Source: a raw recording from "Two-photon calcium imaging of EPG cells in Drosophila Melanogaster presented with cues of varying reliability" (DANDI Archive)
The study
The authors image EPG neurons, the head-direction (compass) cells of the Drosophila central complex, in head-fixed flies walking on an air-supported ball with a visual stripe and/or wind as direction cues. It asks how cue reliability shapes the head-direction signal, and how cues are combined and learned.

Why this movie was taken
One of many recordings across flies and cue blocks. Adult female fly 39 (60D05/GCaMP7f) has wind as its only direction cue, in closed loop (it moves with the fly's own turns), after a block pairing stripe and wind. Two-photon imaging of the protocerebral bridge, which runs across the frame; each half maps the full circle of directions. GCaMP7f brightens with calcium. Top: fluorescence, mean of 12 planes. Bottom: rise above each pixel's 20th percentile in this clip; leftover brain movement also shows there. 183 frames, 0 to 59.49 s, about 0.33 s apart, 3 volumes averaged per frame; motion-corrected in plane, smoothed, fixed contrast, rotated and possibly mirrored. Scale not recorded. Ball heading, sampled every 1.5 s: within 4° of the start until 30 s, then turning between about -8° and -60° from 31.5 s, constant at -12° from 51 s. The excerpt had the most turning of three random stretches.

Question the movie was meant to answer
Where along the bridge is calcium activity, and does its position or strength change over time or with the fly's turning?

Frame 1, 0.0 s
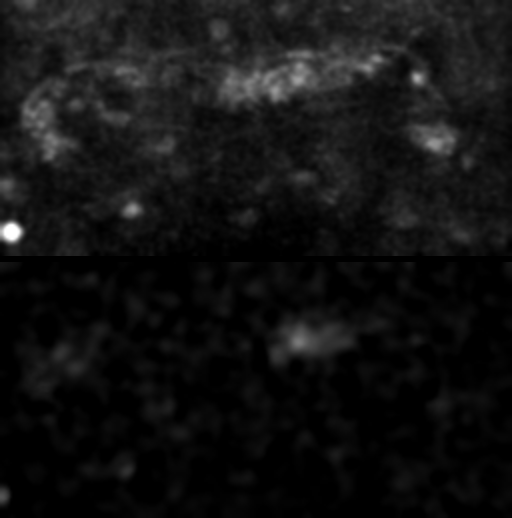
The EPG neurons are the fly's compass cells. From other work, each has dendrites in one wedge of the ellipsoid body and sends an axon to one glomerulus of the protocerebral bridge. Local excitation and broad inhibition, partly through Δ7 interneurons in the bridge, confine activity to one bump on the ring. Because the two halves each carry the full circle in the same order, that bump appears twice in the bridge, about one map length apart. When the fly turns, angular-velocity input through PEN neurons pushes the bump around, while sensory cues anchor it. Here wind is the only cue, so the recording can show whether the compass holds its position at rest and moves with the later turns.

EPG arbors now mark the bridge as a bowed band, with the strongest GCaMP7f near the middle and at both lateral ends. Fluorescence above baseline is modest and concentrated in the medial part of one half, with a fainter, patchy rise at the far lateral end of the other. That medial–lateral pairing is what two copies of one bump should look like, though the weak partner is near noise level. The heading is steady, so the compass is probably holding one direction at low strength.

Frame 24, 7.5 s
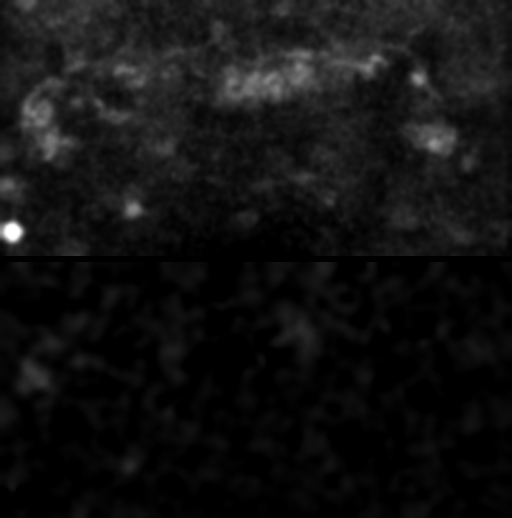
The compass keeps its position while its activity weakens. EPG activity stays in the same medial part of one half, is strong again near 3.9 s, then falls close to baseline by 7.5 s, and the raw GCaMP7f there dims too. Its partner at the far lateral end of the other half contracts into a compact patch that recurs at one place and outlasts the medial decline. That recurrence strengthens the earlier reading of two copies of one bump.

The heading is also steady, so a fixed position is what an anchored or simply undriven ring should show; this stretch cannot say whether wind is doing the holding. GCaMP7f decays faster than this multi-second fall, so the EPG cells are probably firing less. In other recordings bump strength drops when flies stand still, so reduced walking drive is a plausible cause, though forward speed is not given. Because the rise is measured against each pixel's own low level, steady firing could persist unseen.

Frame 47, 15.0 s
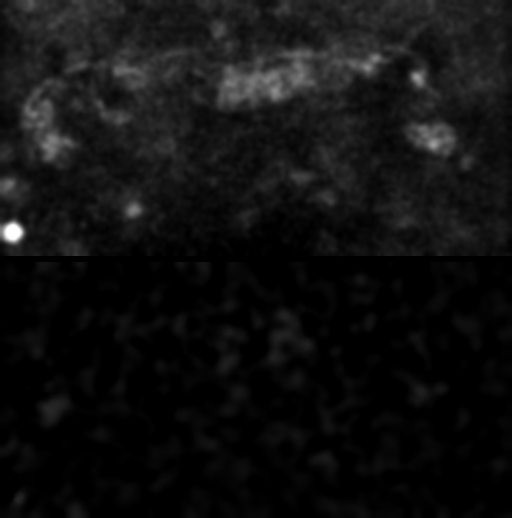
The compass loses strength in stages rather than staying flat. EPG activity at the same medial site flares briefly near 8.5 s and again near 10.5 s, each time as strongly as in the first seconds, and the second flare also lights the lateral partner. The ring is therefore still favouring its old direction, probably through short bouts of EPG firing. No clear bump travels along the bridge.

From about 12.7 to 14.1 s almost nothing rises above baseline. Faint activity returns by 15.0 s, slightly further along the bridge in the same direction in both halves, at the medial edge and at the opposite lateral tip. A small drift of one bump would do this, but the signals are too close to noise to call it movement here. Heading has not changed, so no turn-driven shift is expected. The EPG arbors still show resting GCaMP7f, so the reporter is not lost. Low drive in a resting fly remains a plausible cause, and this quiet stretch probably helps set the baseline, hiding any steady low firing.

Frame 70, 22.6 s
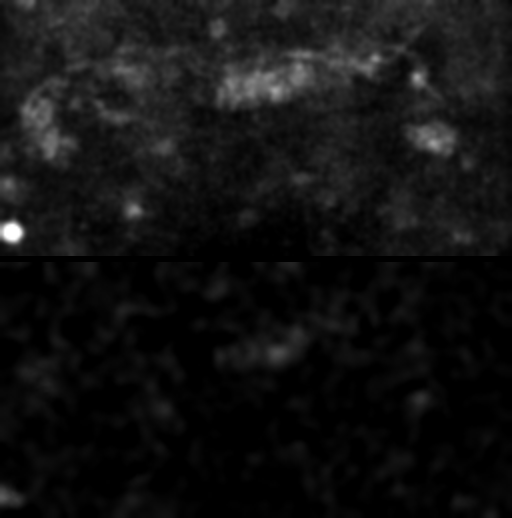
The compass remains quiet, but its faint activity now sits a little closer to the midline seam than at first. EPG activity is shared more evenly between the first medial site and the glomerulus on its midline side, and the lateral copy likewise divides between its first site and the very tip. Because both copies spread the same way, the slight shift at 15.0 s looks like a small lasting drift or broadening of one weak bump, although brain movement could add to so small a change.

Near 19.9 s the medial and far lateral sites brighten together, and both are nearly gone by 21.2 s. At 22.2 s they flare together again, this time with the strongest medial activity of the interval, then fade within a frame or two. Such paired flares support a ring weakly holding its direction through brief bouts of EPG firing.

At 22.6 s the fading medial rise is broader and a small spot appears at the other lateral end. A bump straddling the seam of the map could light both lateral ends, but leftover brain movement could do the same at this strength. Heading creeps by only about 2°, so this stretch cannot test whether wind anchors the compass.

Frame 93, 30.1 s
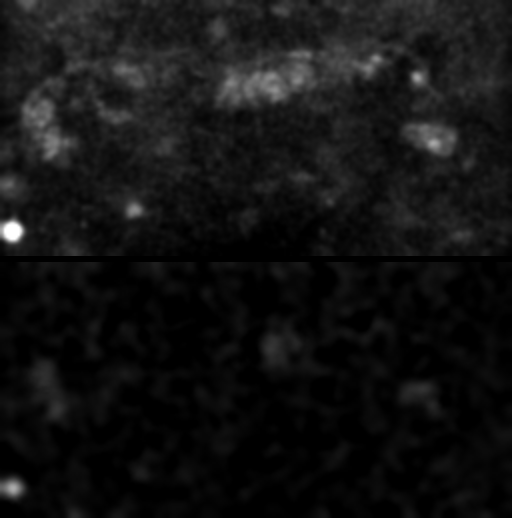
The compass stays quiet right up to the end of the steady-heading period, with no lasting change in the position or strength of EPG activity. The medial site carries a faint rise through most of the interval, narrowing to a small patch near 27.5 s. The lateral ends come and go: the one on the same side as the medial patch is brighter around 23.9 to 26.1 s, nearly gone by 28.8 s, then back at 30.1 s, when the opposite end also rises weakly.

Activity at the medial site and both lateral ends would fit a weak bump near the seam of the map, so the single medial–lateral pair described earlier may be too simple. However, the same-side lateral rise appears as a crescent at 26.1 s and along one edge of the glomerulus at 30.1 s, which leftover brain movement could produce. Recurrence at the medial site remains the better evidence for a weakly held direction. Nothing yet shows activity building before the turns recorded from 31.5 s, which will be the first real test.

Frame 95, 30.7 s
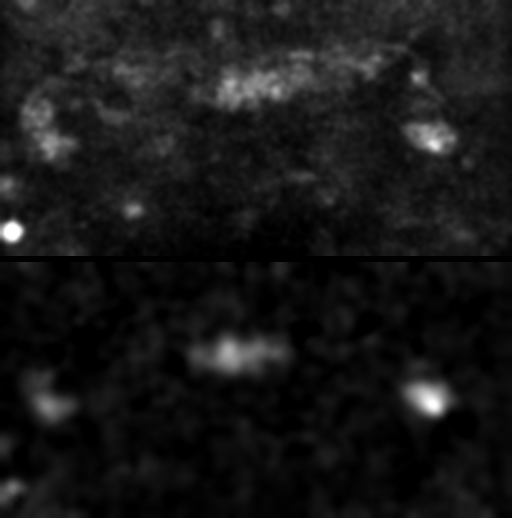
The compass abruptly becomes active: within about 0.6 s, EPG activity rises together in the medial bridge and at both lateral ends. The rise is already visible at 30.4 s and stronger at 30.7 s. It is greatest in the lateral glomerulus on the side of the earlier medial patch, which also brightens in raw GCaMP7f while the arbors stay in place, so brain movement is an unlikely cause.

Meanwhile the earlier medial patch falls silent, and the peak lies just across the midline in the opposite half. Since that half's medial edge shares its direction with the brightest lateral end, this is what one bump straddling the seam and displaced across it would look like. The seam reading now looks better than the single pair described early on.

Walking-related drive could strengthen the bump: in other recordings, more forward walking comes with a stronger EPG bump (PMC5440168). Turning explains the displacement less well. Heading differs by only 5° between the samples at 30 and 31.5 s, while the peak moves by about two glomeruli, some 90° of the map if taken literally. These glomeruli already had high resting GCaMP7f, so part of the jump may be an existing broad bump gaining strength on one side. A change in the offset between heading and bump, or a brief turn between samples, could account for the rest.

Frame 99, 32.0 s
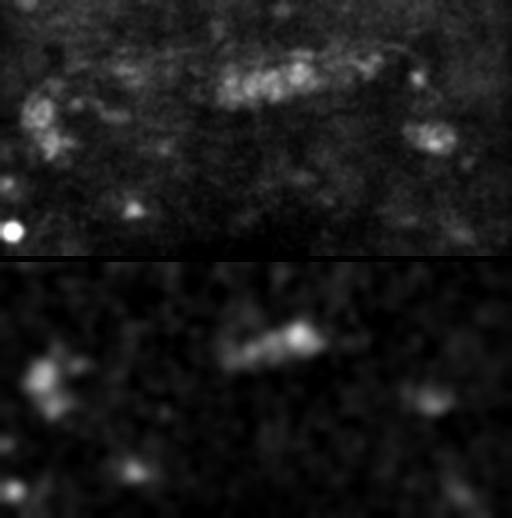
The compass bump now moves. EPG activity holds near the seam until about 31.4 s, strongest in one lateral glomerulus and in the medial edge of the opposite half. By 31.7 s a weak second medial patch appears beyond the seam, and by 32.0 s it is the medial peak while the old one fades. The first lateral glomerulus dims as the opposite end brightens, its peak now slightly inward of the tip. Raw GCaMP7f shows the same exchange.

Both copies therefore shift the same way along the bridge, one leaving an end as the other enters at the far end, as one bump crossing the seam should. This strengthens the seam reading and reverses the shift seen at 30.7 s, returning the medial peak to the half used at rest.

The heading record shows turning from 31.5 s, so PEN input probably drives the shift, with wind perhaps contributing. The gap at 31.7 s leaves a hop possible, though volume averaging and GCaMP7f decay could blur a slide. Spots off the bridge also rise, so some brain movement is likely, but it would not readily produce this exchange.

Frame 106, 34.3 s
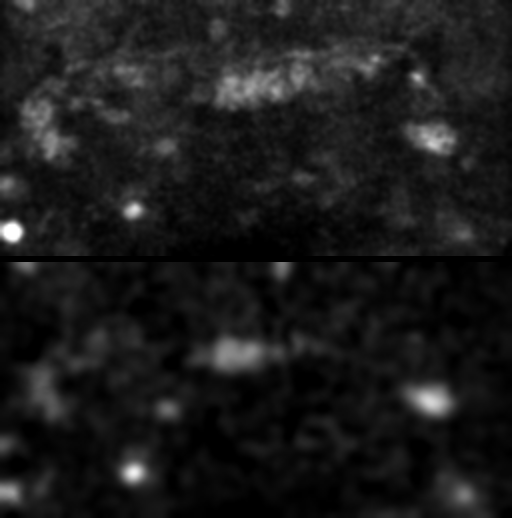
The compass bump strengthens at its new position, weakens abruptly, then reappears on the other side of the seam. EPG activity peaks at 32.4 to 32.7 s in the medial part of the half used at rest and at the far end of the opposite half. By 33.3 s both sites have dropped to about a third or less of their peak rise, a fall fast enough to suggest that firing there dropped sharply.

Weak medial activity then lies on both sides of the seam, with a small revival of the first pair at 34.0 s. By 34.3 s the peak is in the opposite half's medial edge, paired with the brighter lateral end across the bridge, nearly the pattern of 30.7 s. Both copies switch together, which supports one bump crossing back.

The fly also reverses: heading is -23° at 33.0 s and -14° at 34.5 s, after turning the other way when the bump first crossed. A bump carried one way by one turn and back by the opposite turn is what PEN input should produce, although two samples cannot time the crossing. Lower walking drive could explain the weak phase. Several spots off the bridge keep changing, so brain movement may add to the dimming.

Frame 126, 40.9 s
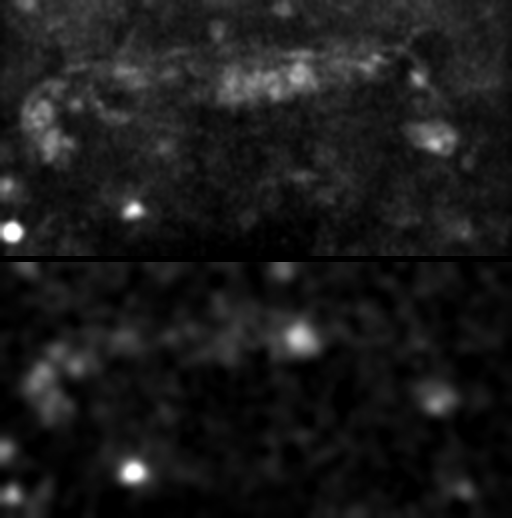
The compass bump stays active and steps back and forth across the seam. EPG activity first holds in the medial edge of the half opposite the resting one, paired with the bright lateral end across the bridge. From 35.3 s both pairs are active, and at 36.6 s the resting half's medial peak briefly leads. The first pair has recovered by 37.6 s and is still present at 40.2 s, apart from a dip near 39.4 s. By 40.9 s the peak has crossed again; its lateral partner brightens while the old pair dims, and raw GCaMP7f redistributes in the same way.

Repeated exchange between the same two pairs strengthens the reading of one bump near the seam. The larger turns fit it: heading goes from -14° to -34° between 34.5 and 36 s as the resting half gains, and from -42° to -60° between 39 and 40.5 s just before the last crossing. The fit is loose, because the bump returns at 37.6 s with only 3° of recorded back-turn and stays put while heading moves to -42°. PEN input may therefore push the bump with other influences, or with turns hidden between samples. The bridge image is streaked at 40.5 s, so the brain probably moved then, but this less readily explains opposite changes within each half.

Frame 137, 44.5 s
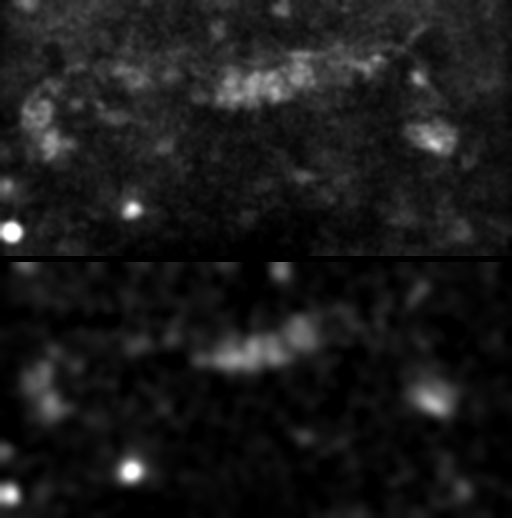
The compass bump first completes its crossing, then spreads over the seam. At 41.2 to 41.5 s EPG activity is sharp in the resting half's medial part and in the lateral end across the bridge; at 41.2 s the other pair is silent. From about 42 s that other pair returns alongside the peak, and by 44.5 s the opposite half's medial glomeruli form the stronger part of a broad medial band while the original patch dims. Raw GCaMP7f shows the same transfer.

The lateral copy agrees: the first lateral end weakens and its remaining activity shifts toward the tip, while the opposite lateral end strengthens from about 42.8 s. Both copies thus move the same way along the bridge. GCaMP7f decay alone is unlikely to explain an overlap lasting about two seconds, so EPG cells on both sides probably fire together.

Heading is level at about -59° from 40.5 to 43.5 s, so the early spread was probably not driven by a turn; the bump may have widened, or drifted a little. The stronger transfer comes as heading starts back, reaching -39° by 45 s, and then PEN input is a likely push. One corner spot off the bridge also brightens, but it cannot readily explain an exchange within each half.

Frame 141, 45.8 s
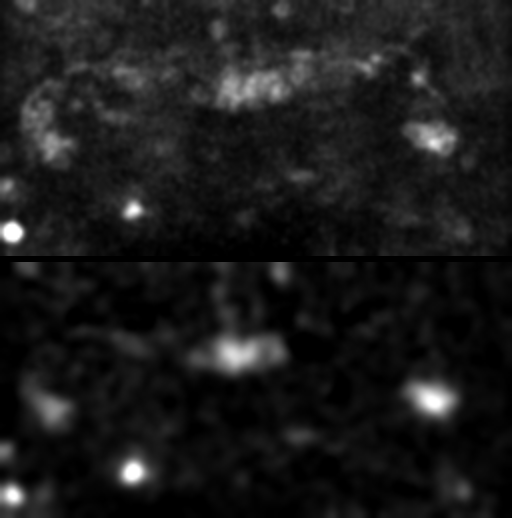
The compass bump completes its return across the seam and settles into a narrower, stronger form. The resting half's medial peak brightens briefly at 44.8 s, along with the inner part of the lateral end across the bridge, then both fade and are nearly silent by 45.8 s. Meanwhile the opposite half's medial glomeruli sharpen into one compact peak, and their lateral partner becomes the brightest part of the bridge, in raw GCaMP7f too.

The bump still overlaps the seam. The resting half's glomerulus right at the midline stays moderately active, and so does its match, the tip of the other lateral end. Both copies have therefore withdrawn by the same amount along the bridge rather than leaving that side completely.

The fly is turning back at the same time, from -59° at 43.5 s to -39° at 45 s and -31° at 46.5 s, so PEN input probably supplies the push. Gain at the leading side with loss at the trailing side also fits ring competition: local excitation builds the new peak while inhibition, probably partly through Δ7 cells, silences the old one. A crossfade remains possible. Off-bridge spots stay nearly constant, so brain movement is an unlikely cause.

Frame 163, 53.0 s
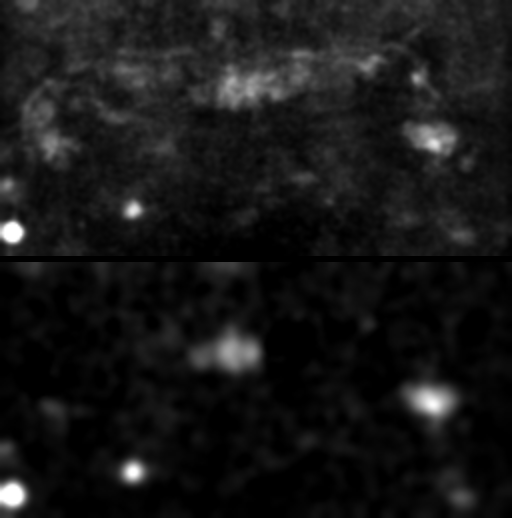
The compass bump stays where it settled, wobbles across the seam, then weakens in place. EPG activity remains strongest in the opposite half's medial glomeruli and their lateral partner. Its trailing edge comes and goes: at 48.0 s the medial band withdraws from the resting half's edge and the far lateral tip dims; from 48.7 to 50.7 s both return; by 51.3 s both retreat again. The two edges change together, and heading does the same: it comes back to -23° at 48.0 s, swings to -35° at 49.5 s, then returns to -12° at 51.0 s. Small turns therefore probably move the bump by a fraction of a glomerulus each way.

By 53.0 s that tip is nearly silent and the main pair has dimmed without moving, while off-bridge spots stay bright. Heading has been constant since 51 s, so the ring is probably holding its position with less walking drive.

The final heading is only 12° from the start, yet the peak lies across the seam from the resting site. The turns have carried the bump toward that site as heading grew more negative, so at -12° it should lie slightly past its starting position, not short of it. That hints at a shifted heading-to-bump offset under wind alone, though the weak resting bump makes its size uncertain. Slow shifts of this kind are known in darkness (PMC5440168).

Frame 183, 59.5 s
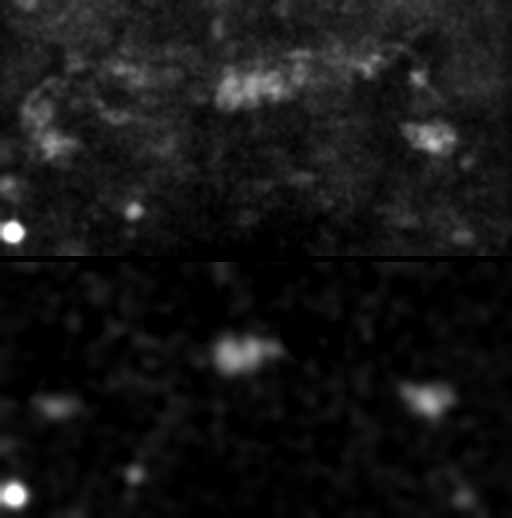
The compass holds one direction while its activity sinks, then rebounds at the end. EPG activity stays in the same medial glomeruli and the same lateral partner as both fade, with the weakest levels near 58 s. With heading constant, a fixed, weakening bump fits an attractor ring keeping its direction with little walking drive, although wind may also help hold it. One off-bridge spot dims too, so brain movement may exaggerate the decline.

From about 58.8 s the rise returns. By 59.5 s the medial peak has about doubled and spreads to the resting half's edge, while the far lateral tip reappears across the bridge. Matching gains in both copies suggest EPG firing, with the bump slightly broader or shifted toward the resting direction. One off-bridge spot stays dim but two others brighten over the same second, so some brain movement cannot be excluded. Heading was last sampled at 58.5 s, so a new turn or step could be starting unseen.

The glomerulus that led at rest stays silent throughout, although heading is within about 12° of its early value. The hint of a shifted offset therefore survives this partial return.

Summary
EPG neurons hold the fly's heading as one bump of activity on a ring, copied into both halves of the protocerebral bridge. From other work, recurrent excitation and inhibition keep the bump single, PEN input shifts it during turns (PMC5440168), and sensory cues anchor it.

From 0 to about 30 s, with heading within 4°, EPG activity above baseline was weak. It recurred mainly at one medial site and its lateral partner in brief flares, the last strong one at 22.2 s, with a near-silent gap at 12.7 to 14.1 s and a slight later spread toward the seam of the map. Around 30.4 to 30.7 s it rose sharply near the seam. Over 31.4 to 32.0 s both copies moved across it in the same direction. The bump dimmed at 33.3 s, stepped back and forth until 40.9 s, was wholly on one side at 41.2 s, spread over the seam from 42 s and returned by 45.8 s. It wobbled there, faded from about 53 s with heading constant, and rebounded at 59.5 s. Walking drive probably sets its strength, but forward speed was not available.

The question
The movie answers this in large part. EPG activity sits in the medial glomeruli and at both lateral ends, best read as two copies of one bump near the seam; the predicted medial and lateral partners rise and fall together (correlation about 0.8 to 0.9 once active). Its strength and position change. The rise averages nearly three times higher around samples with turning than around still ones, and other sessions show the same direction of change, yet the late fading shows that strength can also change at constant heading. Position follows the larger turns in direction: toward the resting site as heading reaches -23° and then -60°, back as it returns, with a small matching wobble at 48 to 51 s. The match is loose. It fails at 36 to 39 s, and its overall correlation (about -0.6 over 14 samples) is only suggestive. Heading sampled every 1.5 s cannot establish which came first or show that wind anchors the bump.

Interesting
First, the resting bump is probably steady and much stronger than the baseline-subtracted signal suggests. Resting GCaMP7f is brightest in the medial and lateral glomeruli the bump uses. In the same fly's stripe session the opposite half's medial glomeruli and their lateral partner are only about half as bright, while glomeruli further along each half are about three times brighter, and background tissue is nearly unchanged. Fixed expression or depth cannot easily explain that. Using both sessions to estimate the floor, the resting bump has roughly 60% of its later strength and already straddles the seam, so the shift at 30.7 s may be smaller than it looks. Confidence is moderate; one session covering all headings would give a firmer floor.

Second, the bump crosses the seam in about 0.6 s near 32 s, but near 44 s both sides stay active together for about two seconds. Recorded turning was similar in both cases, about 10° per second near 32 s and 13° per second after 43.5 s, and the overlap began while heading was level. A fast turn against a slow one is therefore not the obvious cause; a hop against a slide, or a narrow bump against a wide one, remains open. Faster imaging with finely sampled heading would separate them.

Third, a spot off the bridge brightens from about 31 s, stays bright while the bump moves to either side, and fades after 52 s. It follows the active period rather than one heading, and does much the same in the stripe session, so an EPG cell tuned to one direction is unlikely. Activity linked to walking or arousal, or brain movement, are the likelier explanations. Tracing it in the unprojected volumes would help.

